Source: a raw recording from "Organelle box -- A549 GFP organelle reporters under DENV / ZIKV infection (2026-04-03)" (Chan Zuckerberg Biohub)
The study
Live human A549 lung adenocarcinoma cells, each well carrying one GFP-tagged organelle marker, were imaged in 3D every 6 h on a spinning-disk confocal in two uninfected wells, one dengue-infected well and one Zika-infected well. The collection allows organelles to be compared across these conditions. With this marker there are 14 uninfected, 9 dengue and 9 Zika fields; fields of one well may overlap and are not independent replicates.

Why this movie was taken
It is one uninfected control field, well B5, not chosen for what it shows. Left: GFP-tagged GOLGA2, a Golgi apparatus marker, as a maximum projection that may not span the whole cell depth; gamma 0.7, fixed contrast, brightest parts can saturate. Right: label-free phase, one plane, reconstructed from brightfield. There are only 4 frames, at 0, 6, 12 and 18 h after the first; filming began a few hours after virus was added to the infected wells. Scale 0.352 µm per pixel, about 210 µm across each panel. Cells can move, divide or detach unseen between frames. Bleaching, drift and focus are uncorrected. Machine-predicted nucleus and membrane channels are not shown.

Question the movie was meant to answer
Without added virus, what do the Golgi marker and the cells look like over 18 h, and does anything change?

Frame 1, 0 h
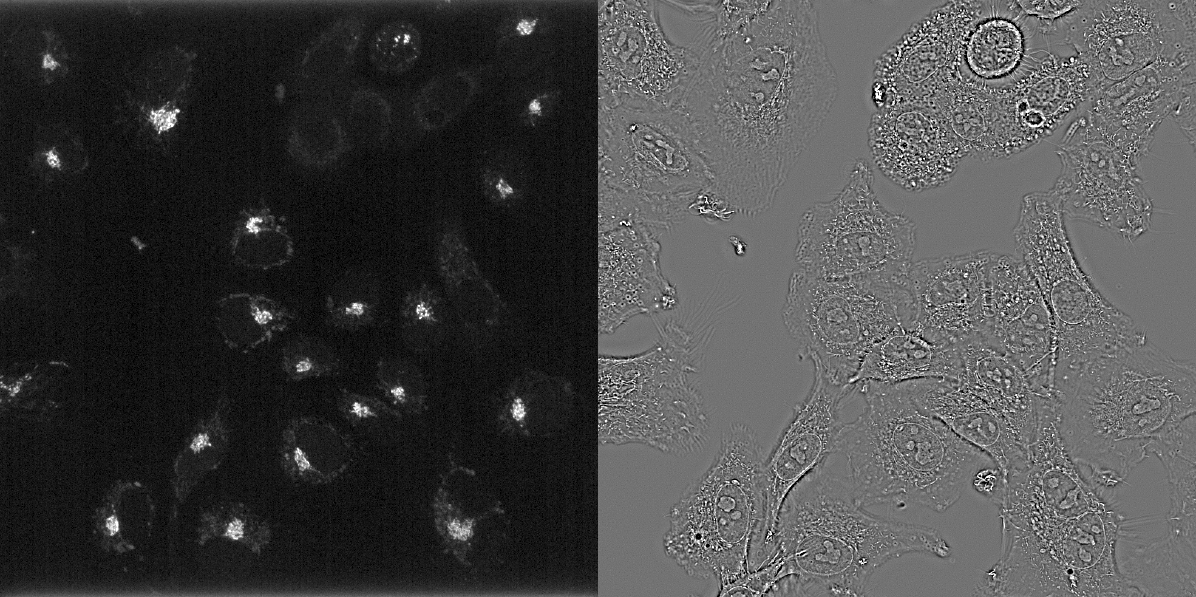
GOLGA2 (GM130) is a matrix protein on the cis face of the Golgi, where cargo arrives from the endoplasmic reticulum. Work in other cells shows that it helps tether incoming vesicles and organise the stacks, while dynein gathers these along microtubules into a ribbon near the centrosome. Dengue and Zika particles mature through this same secretory route, so these uninfected A549 cells show how much Golgi shape varies without added virus.

At the start, the cells are mostly spread and in interphase, with intact nuclei and distinct nucleoli in phase, growing as a patchy layer that leaves roughly a quarter of the field bare. Most labelled cells keep one dense, knotted Golgi against one side of the nucleus, as expected for a centrosome-anchored ribbon. The organelle is not uniform: in at least five cells, including two neighbours in the close-up, fainter elements are strung from the cluster around the nuclear edge. In RPE1 cells the Golgi is compact in G1 and spreads around the nucleus through S and G2 (PMC7290758), so some of this variation may be cell-cycle stage. One cell appears to hold two abutting nuclei beside a single broad Golgi.

A group of granular cells, and an elongated cell elsewhere, show only a dim perinuclear haze with no dense cluster, probably from little tagged protein or a dispersed Golgi. On that group, a rounded cell carries a few larger GOLGA2 bodies and many small spots in a hazy background. Mitotic Golgi breakdown or a stressed, detaching cell could explain it; one frame cannot decide.

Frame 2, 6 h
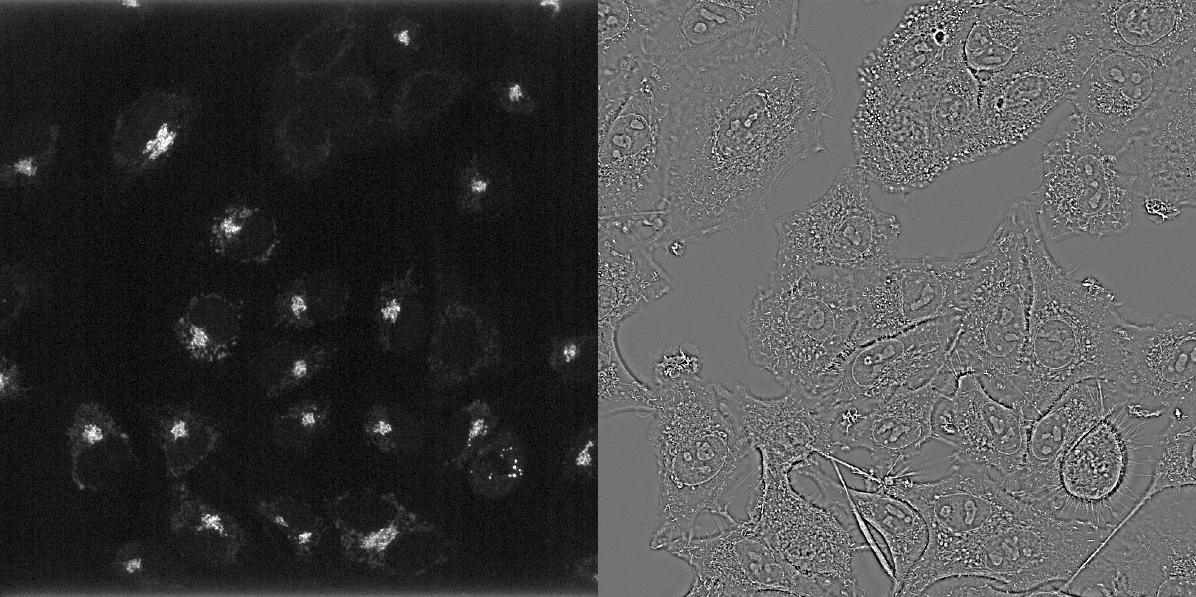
Most cells keep a single compact, juxtanuclear Golgi while they migrate, reshape and narrow the gaps, so the ribbon is repositioned rather than lost. In the cell with fainter elements strung around its nucleus, the dense GOLGA2 cluster now lies about a third of a turn further round the nuclear edge, with separate fragments beside it. The centrosome probably moved with it as the cell changed its polarity, although the nucleus could have turned instead.

The rounded cell on the granular group is gone, and a spread cell with one compact Golgi occupies its place. Its nuclear outline is intact but deeply lobed, or two nuclei overlap. If it is the same cell, or a daughter, the Golgi reassembled, which argues against death. A normal division should leave two labelled daughters, and only one lies there, so a daughter may have left the field or cytokinesis may have failed; no division was seen.

Lower in the layer, another cell has rounded up, held by radiating retraction fibres, with bright GOLGA2 spots in haze. This fits mitotic Golgi disassembly, when CDK1 phosphorylates GM130 in other cells (PMC6754406), although condensed chromosomes are not clear. Near it, a cell with two nuclei shares one broad Golgi lying between them, probably the two-nucleus cell seen at the start.

The granular cells stay dim. Six hours is longer than mitotic dispersal should last, but a faint haze without any cluster cannot separate low expression from a lasting dispersed Golgi.

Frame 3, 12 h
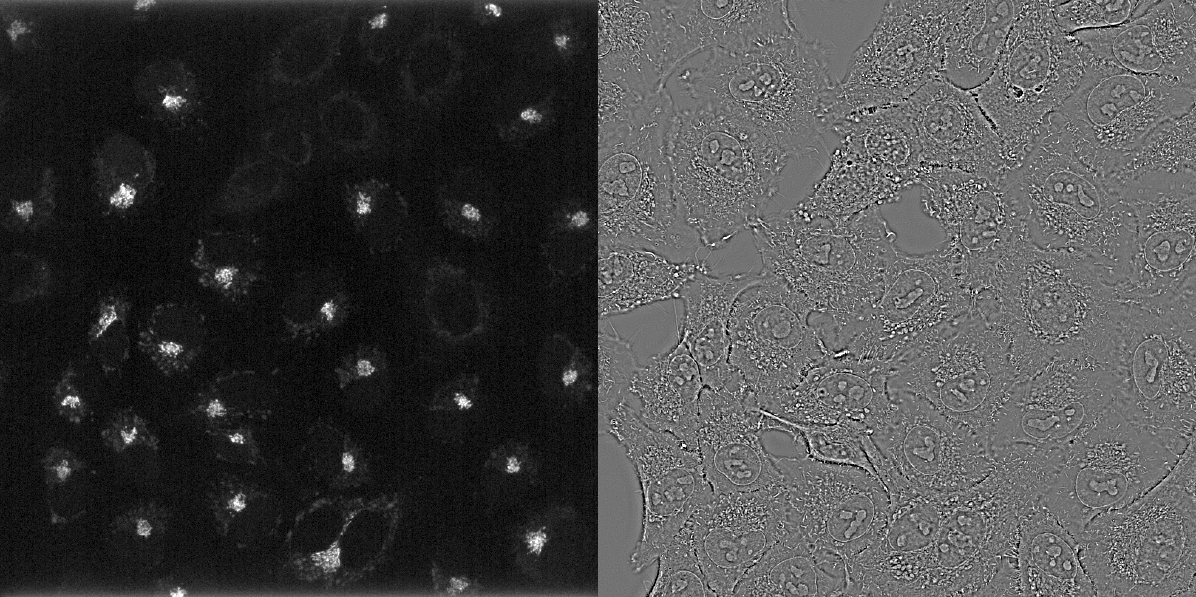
The A549 cells have spread and moved into most of the open gaps, making a nearly continuous layer with only about 3-4% of the field still bare. Compact Golgi bodies rise from about 26 to 32; division or immigration could explain this, and six-hour gaps cannot separate them. The cell rounded at 6 h is no longer visible, and flat cells with intact nuclei and compact Golgi occupy its neighbourhood. This fits completed mitosis and Golgi reassembly, but daughters cannot be assigned.

Golgi position stays dynamic in some cells while its organisation persists. In the cell whose cluster had changed sides by 6 h, the dense GOLGA2 cluster has now stayed on nearly the same side of the nucleus. Its neighbour in the close-up is the one that changed, its cluster shifting by about a third of a turn around the nucleus. Both clusters are still flanked by fragments, so such partial dispersal lasts for hours in some uninfected cells and is too long-lived to be mitotic breakdown.

Near the lower edge, the two-nucleus cell keeps one Golgi in the notch where its nuclei meet, with strands running along both, which fits a binucleate cell sharing one ribbon. The granular group has loosened but stays dim, still without a compact cluster, so either low expression or a lasting dispersed Golgi remains possible.

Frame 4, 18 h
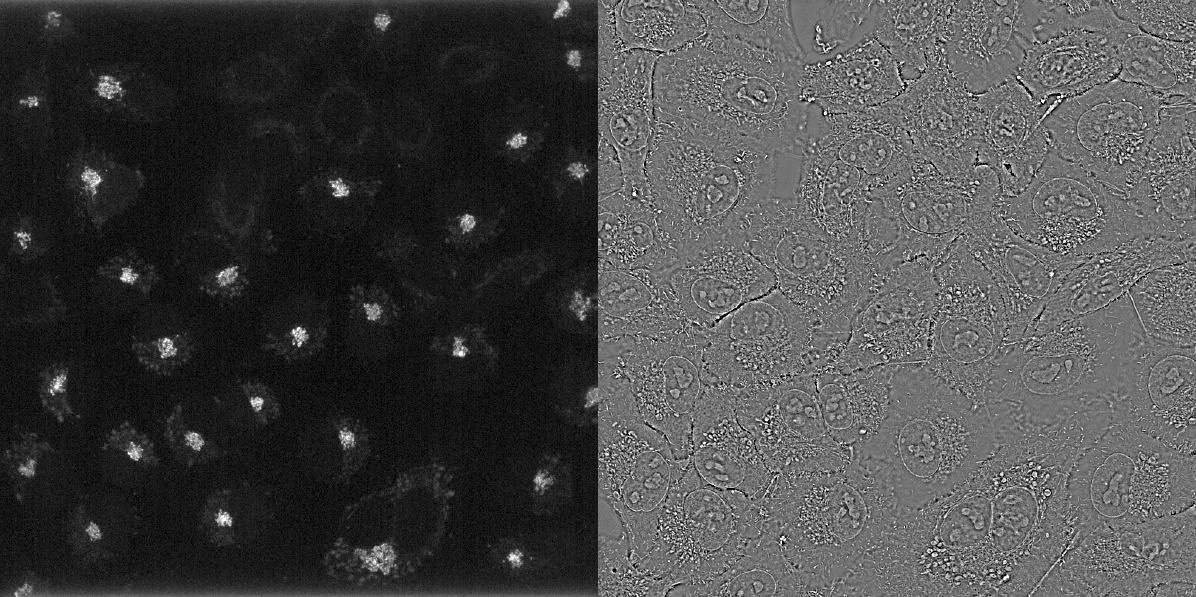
The A549 cells have closed nearly all of the remaining gaps, and contacts now run almost continuously through the layer. No clearly rounded mitotic cell is present, and compact Golgi bodies have stopped increasing, at about 31, though divisions could have passed unseen. Golgi bodies still shift with their cells, yet most labelled cells keep one dense juxtanuclear GOLGA2 cluster, consistent with continued centrosomal anchoring.

Long strands along the nuclear edge have become scarcer. The two neighbouring cells that carried them have largely lost them and now show a cluster surrounded by puncta. The puncta themselves are no more numerous per Golgi than before. Many coincide with round vesicles seen in phase, so they could be late endosomes, lysosomes or lipid-storing bodies rather than Golgi fragments. Simple autofluorescence is an incomplete explanation, because comparable granules in the dim cells carry much less signal; some tagged protein may reach these vesicles, or the granules may differ. Fewer strands with dense clusters would also fit more cells being in G1, but no channel reports cell-cycle stage.

The probable binucleate cell keeps its two nuclei side by side, with one broad Golgi beneath and puncta looping around both, which strengthens the shared-Golgi reading. Several cells remain dim with no compact cluster. Over 18 h, then, the layer fills in without any lasting, field-wide Golgi dispersal.

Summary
GOLGA2 marks the cis-Golgi, the entry side of the secretory pathway. In other cells, dynein gathers Golgi stacks into a ribbon near the centrosome, and mitosis temporarily takes the ribbon apart. At 0 h, A549 cells form a patchy layer, and most labelled cells hold one dense Golgi beside the nucleus; several add fainter elements around the nuclear edge. By 6 h the cells have migrated and reshaped, carrying the Golgi with them. A rounded cell seen at 0 h has been replaced by a spread cell with a compact Golgi and a lobed or double nucleus, while another cell, held by retraction fibres, shows scattered GOLGA2 spots. By 12 h that cell too is no longer visible as a rounded cell, and flat cells occupy its neighbourhood. This fits reversible mitotic dispersal, though no division was caught. Bare area falls from about a quarter of the field to about 15% at 6 h, 3-4% at 12 h and almost none at 18 h. Compact Golgi bodies rise from about 21 to 32 by 12 h and then hold, through division, immigration or both. Dense juxtanuclear clusters persist, while long strands along the nuclear edge become scarcer at 18 h.

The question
The movie answers this partly. Without added virus, most labelled cells keep one dense juxtanuclear Golgi in all four frames, while some show extra peripheral elements and others stay dim. The clearest change is the layer filling in, from 0 to 12 h. Scattered GOLGA2 spots occur in rounded cells at 0 and 6 h, but no field-wide dispersal follows. Another uninfected field contains paired rounded cells with scattered GOLGA2 spots in both, which supports the mitotic reading. Puncta around the clusters do not become more numerous per Golgi, and many lie on vesicles visible in phase. The late loss of strands is not shared by every control field. Six-hour gaps prevent secure tracking or counting of divisions. One field cannot represent all controls, and it says nothing by itself about dengue or Zika effects.

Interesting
1. Long nuclear-edge strands fall from about one per two Golgi bodies at 0 h to about one per six at 18 h, and two neighbouring cells change from ringed to cluster-and-puncta form. In RPE1 cells the Golgi is compact in G1 and extends around the nucleus in S and G2 (PMC7290758), so a filling layer with more G1 cells could explain it; focus or projection depth could too. Confidence is low to moderate. Test with a cell-cycle reporter at different plating densities, plus LAMP1 and untagged cells to identify the puncta.

2. A large, probably binucleate cell has one broad Golgi serving both nuclei at 6, 12 and 18 h, and probably already at 0 h. Failed cytokinesis or fusion followed by centrosome clustering could explain it. The lobed or double nucleus that replaces the rounded cell of 0 h may be a second case. Confidence is moderate to high for the first cell's binucleation and low for its origin. Test with membrane and centrosome labels and imaging every few minutes.

3. Dim cells persist throughout, first mostly within one granular group, and show a perinuclear haze without even a faint cluster. They may express little or no tagged protein, or have a lasting dispersed Golgi. Confidence is high that low signal persists, but low about its cause. Test by staining total GOLGA2 and a second Golgi protein, and by lineage tracking.

